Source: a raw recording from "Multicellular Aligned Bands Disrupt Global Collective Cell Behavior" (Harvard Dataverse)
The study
The authors confine primary pig aortic valve interstitial cells to microcontact-printed circular collagen islands on soft polyacrylamide gels (about 20 kPa) and study their collective behaviour. Cell type is inferred from the paper, as the files are unlabelled and the archive also mentions fibroblasts.

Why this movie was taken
It is one of many islands imaged about daily in standard medium (DMEM, 10% FBS), with no drug or calcium depletion. The single panel is 10x phase contrast (grey), with no fluorescent marker; a caspase dye was reportedly added before imaging but is not shown. The island is nominally 400 µm across; scale is about 1 µm per pixel (inferred). Four frames: culture day 1 (0.0 h, about 24 h after seeding), day 2 (27.5 h), day 3 (50.8 h) and day 4 (80.1 h). Medium was reportedly changed every 48 h. Single cells cannot be followed between frames. The island was relocated and cropped each day, so focus, contrast and position vary; black margins lie outside the camera field. Background was evened out and one fixed contrast applied.

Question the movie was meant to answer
How do the number, shape and arrangement of cells on a confined circular island change, if at all, over four days of culture?

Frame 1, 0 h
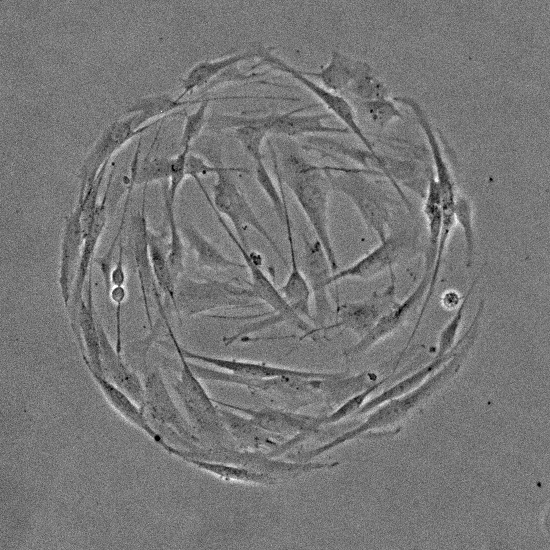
Aortic valve interstitial cells are the fibroblast-like cells that maintain the valve leaflet's collagen matrix, and when activated they become contractile myofibroblasts. Here they should grip the printed collagen through integrin adhesions and pull on the soft gel with actomyosin, while the surrounding bare polyacrylamide offers little to hold. The circle therefore sets a boundary that spreading, division and cell-cell tension must work within, and the daily images ask how cell number, shape and arrangement change under that limit.

About a day after seeding, the cells have attached and spread but do not yet cover the island. Cell-free gaps remain between long spindles and broader, flatter cells, and many thin processes cross neighbours. Cells at the rim lie along the boundary and curve with it, making an incomplete ring, probably because their adhesions run out at the collagen edge. Interior cells point in several directions, with only local parallel groups. At the upper-right rim, a few flattened cells reach about 15 µm past the circle traced by the other rim cells. A neighbouring spindle cuts across inside them, so they may simply have spread to the true printed edge rather than escaped it.

Near the left rim, two rounded, phase-bright bodies sit end to end with thin processes at their outer ends, probably daughters finishing cytokinesis, which suggests the population is proliferating. A single round, granular cell near the right rim could be dying, loosely attached or mitotic; phase contrast alone cannot decide.

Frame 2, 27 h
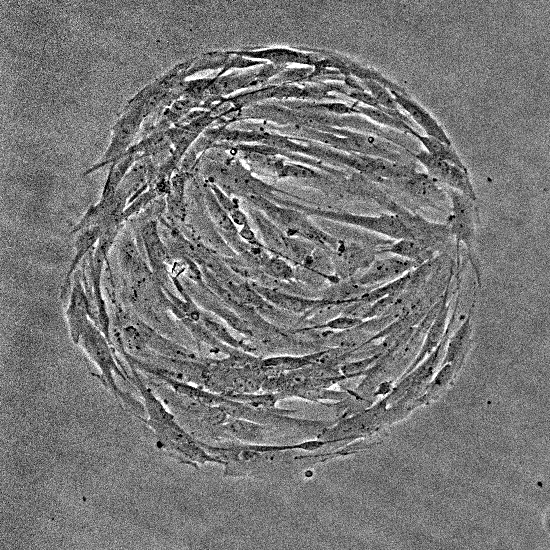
The valve interstitial cells have filled most of the island and organised into a crowded, largely aligned sheet. Proliferation is the likely main source of the added cells, with further spreading helping to close the gaps. Only narrow slits now separate many neighbours, although the sharper contrast exaggerates cell edges. Two compact bodies lying end to end in the upper-left interior, with thin processes extending from them, may be recent daughters.

The rim has thickened from an incomplete ring into a band several cells deep, especially at the upper left. Elongated rim cells now reach as far out at the upper right as the flattened day-1 cells did, so those cells had probably filled the printed area rather than left it. Inside, the scattered directions of day 1 have given way to long curved arrays, and overall alignment of the interior has about doubled (0.31 to 0.63, where 1 means all parallel). The arrays bend sharply around the upper-left interior and converge toward the right rim, so alignment is not simply concentric. Elongated cells probably align by crowding and contact guidance, with the boundary orienting the outer cells and actomyosin tension perhaps reinforcing the pattern. A few processes overshoot the left edge, by up to about 25 µm.

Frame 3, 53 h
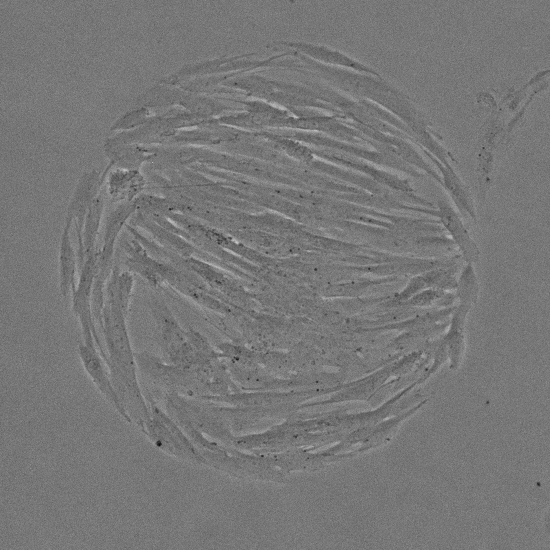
The interstitial cells have straightened their interior arrangement while staying within the circle. The sharp bend of the upper-left interior now lies some 85 µm away, close to the left rim. A broad, nearly parallel band therefore spans most of the island, fanning out from the left side and ending abruptly at the right rim, and interior alignment has risen from 0.63 to 0.89. Rim cells still follow the boundary, so orientations clash most at these two opposite sides. Spindle-shaped cells grown in small discs reproducibly show just two such clash points [PMC8767198], because neighbours favour parallel packing while the edge demands curvature. Actomyosin tension along the band may help, but forces are not measured here.

The sheet remains nearly continuous, with no obvious rise in cell number, though weaker contrast hides cell borders. The possible daughter pair is no longer recognisable. A smooth patch at lower left is either a very thin, spread cell or a gap. Beside the left pole, a compact granular body could be a dying cell or debris. A faint, granular, branched strand lies beyond the upper-right rim; it could be cells loosely held on the gel or drifting debris, so it is weak evidence for adhesion outside the island.

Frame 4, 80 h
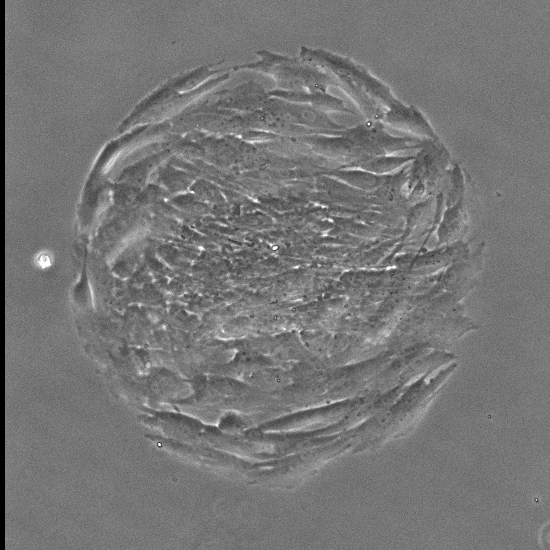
The interstitial cells keep their two-pole plan, but the sheet has lost its smooth local order. Across the left and central interior, long parallel cells have given way to a mosaic of short outlines and fine streaks, and local coherence has fallen by about a third. Most of this texture still runs along a common axis, turned roughly 17° from that of 53 h. One pole remains near the left rim. The other clash point now lies at the upper-right rim, about 125 µm along the edge from its earlier place, where arrays converge on a dark, granular cluster. The long-range pattern has therefore reoriented rather than dissolved.

Short outlines could be compacted cells, or pieces of long cells seen through overlapping layers. The mosaic is sharp while many rim cells carry broad halos, which suggests that the sheet is no longer flat, through layering, doming or deformation of the gel. The focal plane also differs from the earlier visits, so focus may add to the texture, and cell number cannot be counted reliably. Continued proliferation in a fixed area could drive crowding. In confined rat embryonic fibroblasts, contractility and cell-cell adhesion drive compaction [PMC8478414], so growth is not the only candidate.

Elongated cells still curve along the upper and lower rim, but the deep left rim band has broken up, leaving a teardrop-shaped cell with a thin process. The right rim is ragged too: its edge lies about 10 µm further in than at 53 h, with pointed processes reaching back toward the boundary but not clearly past it. This suggests local retraction. The smooth lower-left patch is now covered. A round, phase-bright body beyond the left edge is probably a detached, perhaps dying, cell, and the strand outside the upper-right rim is gone.

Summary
Valve interstitial cells grip the printed collagen but find little hold on the surrounding gel, so spreading, division and contraction play out inside a nearly fixed circle. At 0 h (day 1), separate spindle-shaped and flattened cells left gaps; rim cells curved along the edge while interior cells pointed many ways. A rounded pair was probably finishing division. By 27 h, proliferation and spreading had probably combined to fill most of the island, with a thicker rim band and long, curved interior arrays. By 53 h, those arrays had straightened into a broad parallel band meeting the curved rim at two opposite sides, as neighbour alignment competed with edge guidance. By 80 h, the two-pole plan survived with its axis turned by about 17°, but smooth local order had given way in the left and central interior to short outlines and fine streaks, and the left and right rims had frayed. Crowding, layering, retraction or a change in tension could explain this; neither force nor depth was measured.

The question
The movie answers this partly. Arrangement is clearest: interior alignment, where 1 means all parallel, rose from about 0.3 (0 h) to 0.6 (27 h) and 0.9 (53 h), then stayed near 0.8 (80 h) although local coherence fell by about a third. Shape changed from well-separated spindles and broad cells to closely packed elongated cells, then to many shorter outlines, which may be compact cells or overlapping long ones. Cell number very probably rose between 0 and 27 h, but later growth is uncertain because borders overlap and contrast varies. The occupied circle hardly grew, staying near 430 µm across on the inferred scale. Two sister islands also kept their overall direction but lost local coherence at 80 h, so this late change is not unique; a third, misshapen island had split open by 51 h. Daily images without nuclear labels cannot give division or death rates.

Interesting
1. Local order fell after 53 h while the long-range axis persisted. This could reflect multilayering, compaction or weakened tension, and a different focal plane may exaggerate it. I am fairly sure of the local disorder, unsure of its cause. Myoblast sheets form second layers at stationary orientation defects [PMC10019763], so layering is plausible. Confocal imaging of nuclei and actin, with traction microscopy and frequent time-lapse, could separate these.

2. The right-hand clash point stayed near the same part of the rim at 27 and 53 h, then lay about 125 µm away at the upper-right rim at 80 h, so an early cell cluster does not fix its place for good. Granular bodies lay near the left pole at 53 h and at the upper-right pole at 80 h. Such sites might favour death or extrusion, which is correlated with orientation defects in epithelial monolayers [PMC10112887]. This is low confidence; mapping orientation against caspase signal across many islands would test it.

3. Confinement held well. The flattened cells at the upper right at 0 h reached no farther than later rim cells, and the pointed processes at the right edge at 80 h did not clearly pass the circle. The clearest overshoot is a few thin processes, up to about 25 µm, at the left edge at 27 h. The ragged right edge at 80 h suggests pulling inward rather than spreading outward. I am moderately certain of this; beads in the gel and frequent imaging would show whether the cells were contracting.

